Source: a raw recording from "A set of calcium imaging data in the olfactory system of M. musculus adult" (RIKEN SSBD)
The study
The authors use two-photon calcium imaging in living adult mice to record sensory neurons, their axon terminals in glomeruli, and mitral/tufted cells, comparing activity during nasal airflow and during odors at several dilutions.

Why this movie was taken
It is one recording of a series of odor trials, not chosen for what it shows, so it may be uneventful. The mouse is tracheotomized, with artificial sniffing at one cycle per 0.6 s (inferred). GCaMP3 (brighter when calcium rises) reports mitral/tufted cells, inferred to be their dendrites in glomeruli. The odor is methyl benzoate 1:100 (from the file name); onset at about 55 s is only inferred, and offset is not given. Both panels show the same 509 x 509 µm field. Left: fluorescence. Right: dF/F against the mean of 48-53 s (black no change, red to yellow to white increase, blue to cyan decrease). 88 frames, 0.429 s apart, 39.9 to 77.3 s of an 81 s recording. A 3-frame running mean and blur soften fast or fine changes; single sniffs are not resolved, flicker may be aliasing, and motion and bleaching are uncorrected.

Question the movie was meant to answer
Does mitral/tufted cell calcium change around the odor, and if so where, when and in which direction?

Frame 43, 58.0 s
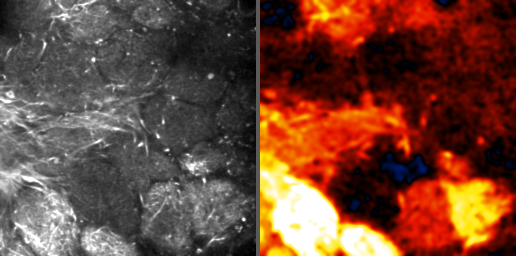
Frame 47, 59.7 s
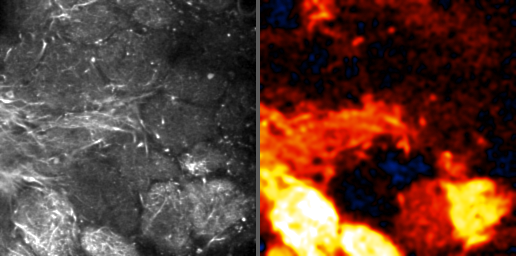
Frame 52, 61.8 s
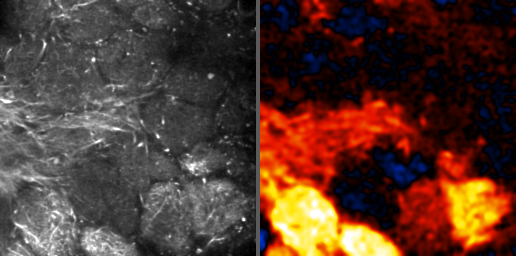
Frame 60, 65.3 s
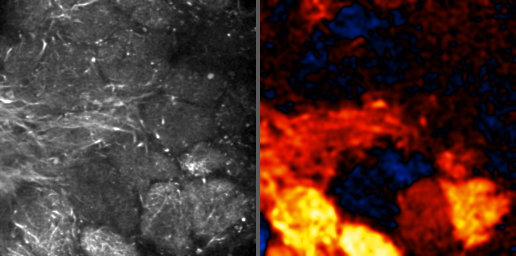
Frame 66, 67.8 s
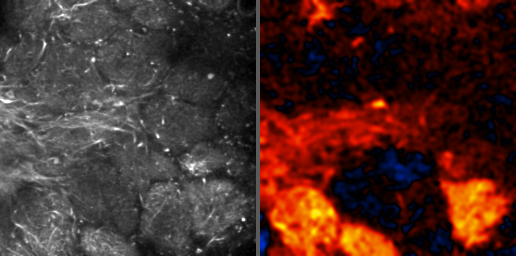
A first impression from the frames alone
A probable single neuron ramps through the odor and peaks after the odor drive ends. Frames: a compact elongated spot brightens from about 58 s, keeps rising while glomeruli and fibers decline, peaks near 70.4 s (two to three seconds after the pair collapses), and is still visible at 77.3 s. A thin process leads from it, and small raised points lie along a course on its other side at 73-76 s. The notes report the same in trials 7 and 9. Inference: persistent firing, integration of weak input, release from inhibition, or slow calcium release from stores in a superficial tufted or other juxtaglomerular cell. Caution: a weak streak at about the same place at 48.1 s, when neighboring fibers showed paired gains and losses, means the spot may be sensitive to small tissue shifts.

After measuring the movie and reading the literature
One cell brightens slowly, then jumps as odor fades
In a mouse smell center, one small neuron-like spot did not brighten when an odor switched on its neighbors, rose slowly over several seconds, rose again as the strongest neighbors switched off, and then faded, in three of three recordings of the same odor.

The tests that would fix the mechanism (different odor lengths, blank trials, cell identification in depth) cannot be run here, so what follows is a secure observation with an uncertain cause.

When methyl benzoate arrives, many glomeruli and a bundle of fibers brighten at about 55.4 s. One small object at the edge of the fibers, about 22 x 9 um with processes on both sides, does not. It begins to rise at 58.4-59.2 s, slows at about 63-67 s, rises again as the strong lower-left glomeruli collapse at 67-69 s, peaks at 70.4-71.7 s at 1.0-1.4 dF/F and has half-fallen by 75-76 s. This holds in 3 of 3 trials of one odor in one field. The second rise, missed by the first reader, exceeds every pre-odor fluctuation in all three, but is only 1.9 SD in trial 9.

Could processing make it? The 3-frame running mean smears timing by about 0.4 s and cannot delay onset by 3 s or raise a falling signal. The gray panel clips at the peak, but never-clipped pixels and the separate dF/F panel agree. Averages across trials were used for maps only; timing and step size were measured in each trial. Shifts are too small, would dim the spot, and bright neighbors stay steady. A repeated tiny focus change is unlikely but has no direct test. The faint 48.1 s streak is probably spontaneous activity: similar events come at other times in the other trials, and a filament 80 um away shares them (r 0.64-0.83). It may be the same cell or a partner.

Why? I favor lasting drive restrained by inhibition and released at the end (40%). A model with a steady input minus the strong glomerulus predicts more of the step, but fits held-out trials better in only 2 of 3, by little, and misses half of the step in trial 7. An apparent early dip depends on which surround is subtracted, so I do not count it. Plain slow integration explains nearly as much of the trace (30%) but too little of the step. Persistent firing could add the tail. 'After the odor drive ends' is too strong: the lower-right glomerulus stays active to about 71 s and stimulus times were not recorded.

Nearest known: PMC4219419 describes slow climbers among mitral cells and glomerular-layer interneurons, occasional mitral off-responses, and none in almost 1000 tufted pairs. PMC3578271 describes OFF cells and rebound after inhibition. What remains new is the combination in one cell, and only if it is tufted is it surprising. The source paper could not be read.

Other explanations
1. Slow integration of lasting input with no inhibition, about 30%. For: plain steady input explains 0.90-0.95 of held-out variance, and the lower-right glomerulus (active to about 70-71 s) 0.89-0.96. Against: predicted step 0.10-0.12 and 0.07-0.15, below the measured 0.25-0.38. No process traced to that glomerulus.
2. Intrinsic persistent firing or store calcium, about 17%. For: long tail. Against: no reason for a new rise at offset. Other regions are active until about 72 s, so 'after the odor drive ends' is true only of some glomeruli.
3. A separate OFF input added to a delayed ON response, about 7%: several regions have a bump at 67.4-68.7 s; cannot be separated from release here.
4. Slow GCaMP3 as full cause, about 2%: the lower-left glomerulus falls from 1.0 to 0.26 within about 1.3 s in trial 7 and the spot's own spontaneous events last about 2-3 s.
5. Motion, focus, bleaching, clipping or neuropil bleed, about 4%. A small repeated axial shift cannot be formally excluded; no z data.
6. A thick dendrite or another cell type instead of a tufted soma: open; alters the label only.

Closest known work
Nearest: PMC4219419 (opened, passages read). In vivo two-photon GCaMP3/5 with 15 s odors; some mitral cells and glomerular-layer interneurons rise slowly or keep rising through the odor; occasional mitral off-responses; no off-responses in almost 1000 tufted cell-odor pairs and over 70% of tufted responses peak within 3 s. Same: slow climb in a long odor. Left as new: a climb plus an offset-timed step in one cell; contrary to their tufted result only if ours is tufted.
PMC3578271 (opened, passages read): juxtaglomerular OFF cells (3% of responders; timing tested with three durations), inhibited cells with rebound in 4 of 7. Same: offset-timed rise. Differs: separate classes, no combined climb in the passages read.
PMC6397952 (opened, passages read): mitral/tufted spikes selective for concentration decrease; no ramp in the passages read.
PMC3610170 (opened, passages read): offset responses tied to sniff bursts in awake mice; here sniffing is artificial (inferred).
PMC3761593 (recalled as post-odor 'afterimage' work; could not be opened): a lead only.

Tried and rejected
Early suppression: not kept as a finding, since it depends on the surround used. Parent glomerulus from pre-odor correlation: none stood out consistently. Left process before odor: r 0.34, 0.66, 0.53 against controls up to 0.39, so weak in trial 7. Suppressed middle glomeruli: anticorrelated over the whole trial (-0.84 to -0.92) but inconsistent before odor (-0.43 to 0.38), so no evidence of a link. Adding the lower-left or fiber signal as inhibition to the lower-right integrator does not improve held-out fits consistently. Lower-left glomerulus integrated alone: time constant at the limit of the search and no step predicted. Motion, puncta, clipping, duplicate-trial checks: none explains the spot. Another region meeting the same late-rise rule: a 20-pixel patch in the noisy right border.

